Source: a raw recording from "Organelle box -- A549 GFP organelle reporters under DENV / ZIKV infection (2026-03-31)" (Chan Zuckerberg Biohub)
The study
Live human A549 lung adenocarcinoma cells, each well carrying one GFP-tagged organelle marker, are imaged in 3D every 6 h on a spinning-disk confocal, either uninfected or infected with dengue or Zika virus. The collection pairs organelle reporters with label-free phase; no specific hypothesis is stated.

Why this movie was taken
It is one field of an uninfected control well (B4), one of 17 control fields (wells A4 and B4) to set beside 9 dengue fields (well C4) with the same marker; it was not chosen for any event. Left: GFP-tagged PEX3, a peroxisome marker, as a maximum projection that may not span the whole cell depth, gamma 0.7, fixed contrast, brightest parts may saturate. Right: label-free phase reconstructed from brightfield, one plane. There are no nuclear, membrane or infection channels. Only 4 frames: 0, 6, 12 and 18 h after the first frame. Scale 0.352 µm per pixel (each panel about 210 µm wide). No virus was added to this well. Cells can move, divide or detach unseen between frames; bleaching, drift and focus are uncorrected. Fields of one well may overlap and are not independent replicates.

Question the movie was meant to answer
In uninfected cells, how do the PEX3 signal (amount, brightness, distribution) and the cells' number, shape and arrangement compare across the four time points, and does anything change?

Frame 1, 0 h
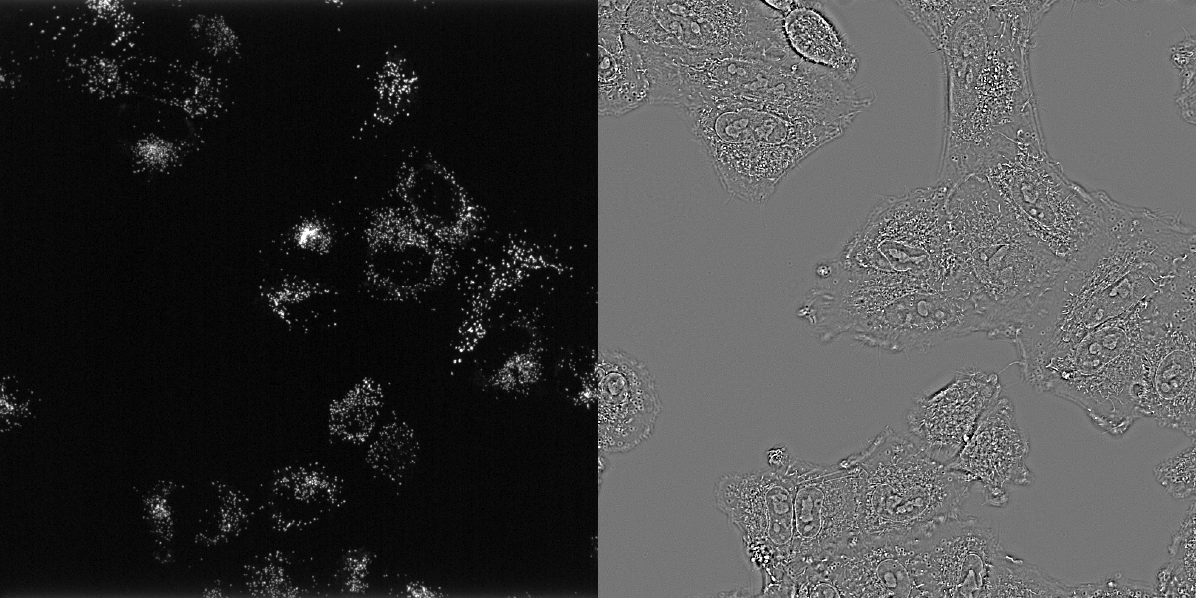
These A549 cells, an epithelial line from human lung adenocarcinoma, carry peroxisomes marked by GFP-PEX3. PEX3 sits in the peroxisomal membrane and docks PEX19, which delivers newly made membrane proteins, so each punctum probably marks one peroxisome or a few too close to resolve. Peroxisomes break down very-long-chain fatty acids, help make ether lipids and handle hydrogen peroxide. They travel along microtubules and multiply by growth and division, so their number and placement reflect both synthesis and transport. In other work, dengue and Zika capsid proteins bind PEX19 and lower peroxisome numbers, though for Zika capsid the loss did not need that binding (PMC8874546); this uninfected well gives the baseline for such a comparison.

At 0 h the cells are subconfluent, covering a little over half the substrate in flat islands with thin lamellar edges. Many nuclei show clear nucleoli, as expected of healthy interphase cells. Peroxisomes are mostly separate puncta around nuclei that exclude them, but each cell arranges them differently: one packs them into a dense cluster beside its nucleus, probably near the centrosome, while others scatter them widely. Puncta in a cell near the top are about twice as bright as is typical, which could reflect reporter level, peroxisome size or cell thickness. Two compact, abutting cells below the central island could be recent daughters, though no division has been seen; if so, they share unequally, one holding about three times the PEX3 signal of the other. A rounded cell on the upper-left island may be entering or leaving division, or only loosely attached.

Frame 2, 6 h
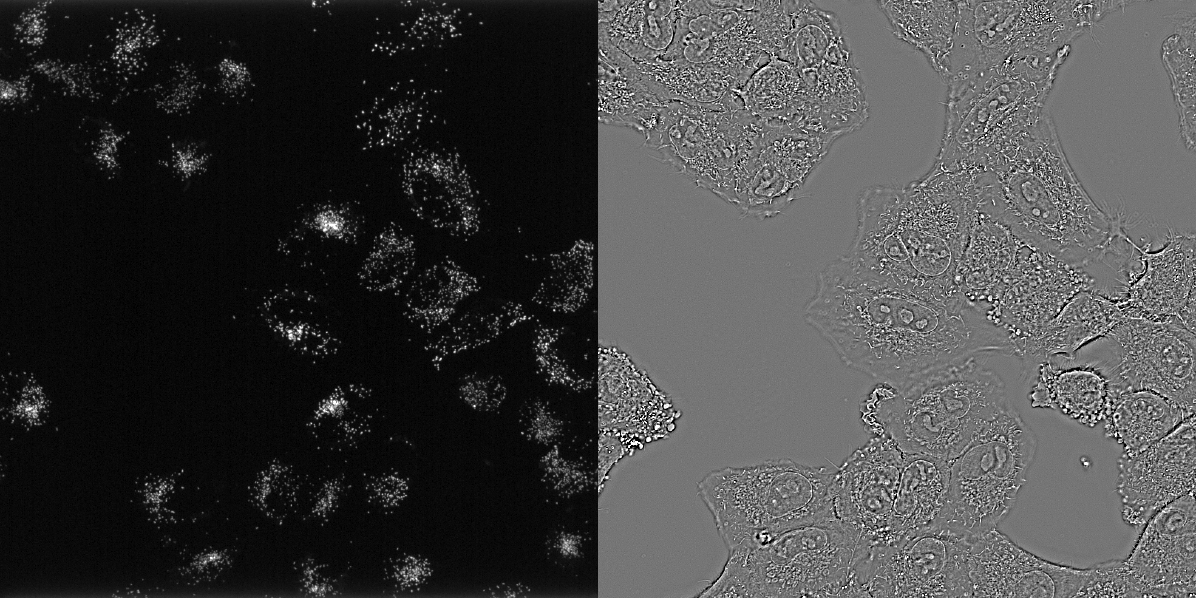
The population is growing and rearranging, and its peroxisomes seem to be shared out faster than they are replenished. Peroxisome-bearing cells rise by roughly half, from about 23 to 34, while resolved puncta and total PEX3 signal each rise by about a sixth, so the average cell probably holds somewhat fewer, as expected soon after division. Migration from outside could also contribute cells. In the central island, the large cell whose peroxisomes ringed its nucleus has given way to two compact, granular neighbours with puncta spread through each. Near the top, one cell with unusually bright, sparse puncta is followed by two with similar puncta, whose summed signal is close to that of the one before. Both pairs are probably daughters that divided an inherited complement, although mitosis fell between frames. Where the two compact cells sat at 0 h, two flat cells with clear nuclei now bridge the islands. If they are the same pair, this fits respreading after division; their signal is still unequal, about two to one, and the brighter now gathers its peroxisomes beside its nucleus.

The densely clustered cell keeps its cluster, slightly loosened, so that layout can persist. Toward the right, thin strands and a newly opened gap suggest neighbours retracting from each other. A small, rounded, blebby-edged cell could be dividing, detaching or stressed, and the compact central pair and a cell at the left edge also carry blebs, so high cortical contractility is not confined to that one cell.

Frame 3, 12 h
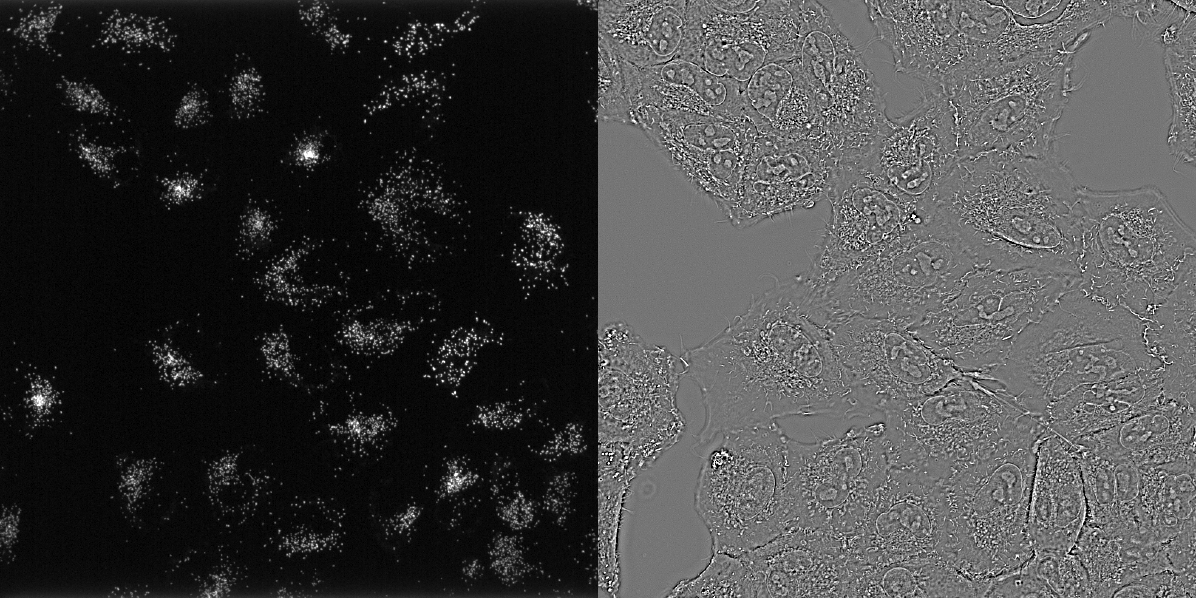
The islands are merging into one sheet, now covering about 85% of the field, as cells multiply, migrate and spread into open substrate. About 41 peroxisome-bearing cells occupy the field, and most of the bay in the lower right has filled. Two compact cells now bridge the upper-left and central islands. One holds a tight juxtanuclear peroxisome cluster and the other a looser, dimmer one; together they carry about the PEX3 signal of the densely clustered cell at 6 h, so they are probably its unequal daughters, although that cell could instead have moved about 25 µm and compacted beside a newcomer. The gap that opened toward the right at 6 h is covered by a broad, flat cell, so any retraction there was temporary. Straight, sharp boundaries between some neighbours may be taut junctions or overlapping edges. The blebby cell is no longer recognisable, so its fate is unknown.

Peroxisomes stay as separate puncta near nuclei, with no population-wide loss, clumping or dimming: typical punctum brightness and spacing match 6 h. One widely spread cell disperses them broadly, while others keep them on one side of the nucleus, probably reflecting each cell's microtubule layout. Two cells near the top retain the sparse, bright puncta of 6 h, suggesting that peroxisome size or reporter level is a fairly stable difference between cells. Crowding alone has therefore not produced a uniform peroxisome response.

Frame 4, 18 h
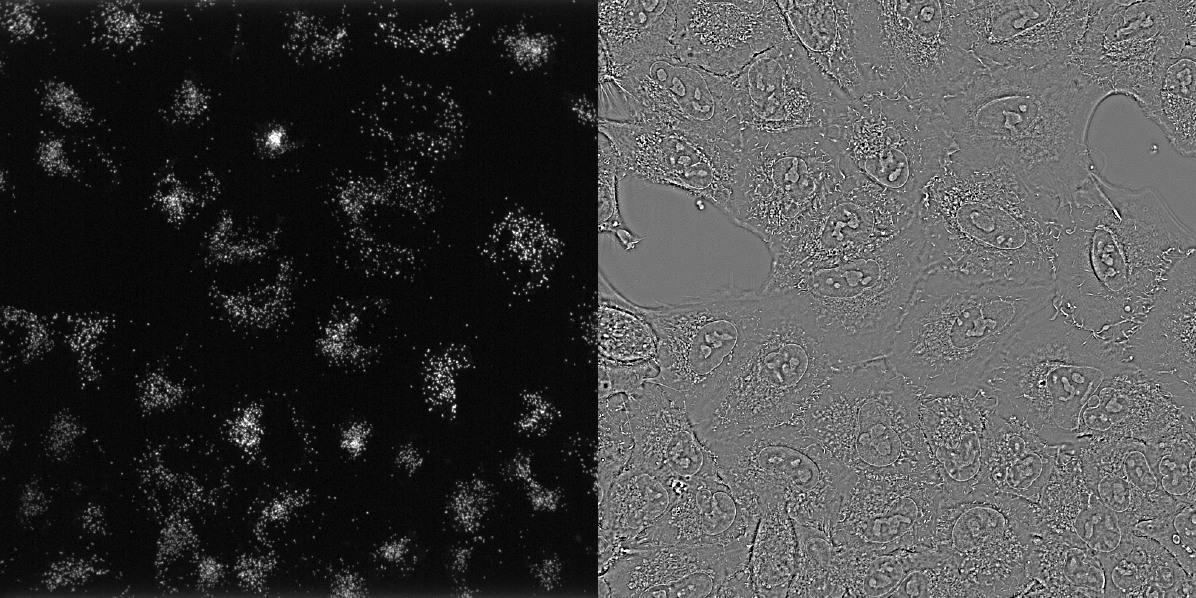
The islands have joined into a nearly confluent sheet covering about 95% of the field, leaving two main open gaps: a smooth-edged oval at left and a rounded remnant at upper right. Cells now fill the lower left, and those along the bottom are smaller and more tightly packed, probably from continued division plus inward migration. Their nuclei and nucleoli remain clear, and no widespread rounding or detachment suggests damage. The smooth, concave gap margins may reflect tension along the cell edges.

Peroxisomes are redistributed within cells without an evident population-wide change per cell, since puncta and total PEX3 signal rise about as fast as cells have increased. Two neighbours right of the left gap now hold them in crescents along one side of their nuclei; these are probably the looser compact and C-shaped arrays of 12 h, reoriented as the cells moved. The densely clustered cell stays at least as tight, half its signal lying within about 2.2 µm of the cluster's centre. Two right-side cells keep puncta about 1.7 times as bright as typical, but one of the two bright-punctum cells near the top, now spread flat, has fallen to the ordinary level, so such differences persist without being fixed; a focus change could contribute. Three lower-left cells carry well under half the typical signal per cell, more than uneven illumination explains, so they probably have low reporter or fewer peroxisomes, or lie partly out of focus. More total signal therefore mainly tracks more cells.

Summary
A549 epithelial cells multiply, move and spread until contacts close most of the open substrate, which falls from about 44% to 5% of the field in 18 h. Their peroxisomes, marked by GFP-PEX3 in the membrane, are known to move along microtubules, multiply by growth and division, and be partitioned between daughters by clustering at the spindle poles (PMC2633614). At 0 h the cells form flat islands, and each cell has its own layout: a dense juxtanuclear cluster, a ring or a broad scatter. By 6 h the islands hold about half as many cells again. Two compact neighbours replace one large central cell, and two bright-punctum cells replace one near the top, probably as daughters that inherited its peroxisomes, although no mitosis was caught. By 12 h the islands bridge, a gap that opened at 6 h has been covered, and the densely clustered cell has probably divided into a tight and a looser heir. By 18 h the sheet is nearly confluent, with two main gaps, and cells along the bottom are smaller and more tightly packed. Throughout, peroxisomes remain mostly separate puncta near nuclei.

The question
The movie answers it partly. Peroxisome-bearing cells roughly double by eye (about 23, 34, 41 and 45), and separate islands become a nearly confluent sheet. Total PEX3 signal rises about 1.7-fold and resolved puncta about 1.8-fold, in step with the area covered, so signal per covered area stays within about 7%; three other control fields likewise gain cover and signal together. Average content per cell probably dips between 0 and 6 h, then holds. Typical punctum brightness falls by roughly a tenth, a change small enough for bleaching or focus to explain. Distribution varies more between cells than between times, with no common drift toward clustering or dispersal. True peroxisome number per cell is unresolved: there is no cell-boundary label, dense clusters merge, the projection may miss depth, and bright puncta may saturate. One field cannot represent the well or show any virus effect.

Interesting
1. Bright, sparse puncta may be inherited. One such cell near the top at 0 h is followed by two neighbours with similar puncta at 6 and 12 h, with similar summed signal at 6 h; by 18 h one has faded to the ordinary level. This could reflect reporter level or peroxisome size passed on and then diluted, the arrival of a similar cell, or flattening and focus. Low to moderate confidence. Test: image every 10 min to follow lineages, and stain endogenous PEX14 and catalase.

2. A tight juxtanuclear cluster appears in every frame. Between 6 and 12 h its cell probably divides: two compact cells then hold about its signal in a 3:2 split, and only one keeps the tight cluster, while by 18 h its neighbour probably opens a crescent. Layout would then not be simply inherited. The cluster could mean strong dynein-driven transport toward the centrosome, local turnover, or reporter overexpression, since high Pex3 clusters peroxisomes in yeast (PMC12238565). The cluster is clear, the division moderately likely, the cause unknown. Test: image every 10 min, label centrosomes and microtubules, depolymerise microtubules, and compare reporter level with clustering.

3. Free edges that curve inward are smooth and taut at every time, from a bridging cell near the top at 0 h to the gaps at 18 h, while outward-bulging edges carry ruffles or thin lamellae. In other epithelia, concave edges close by a purse-string and convex ones by crawling (PMC12527913), so A549 edges may follow the same curvature rule, or concave edges may simply be stretched between adhesions. The shape is clear, the mechanism a guess. Test: label F-actin and myosin, cut the margin by laser, and inhibit ROCK.

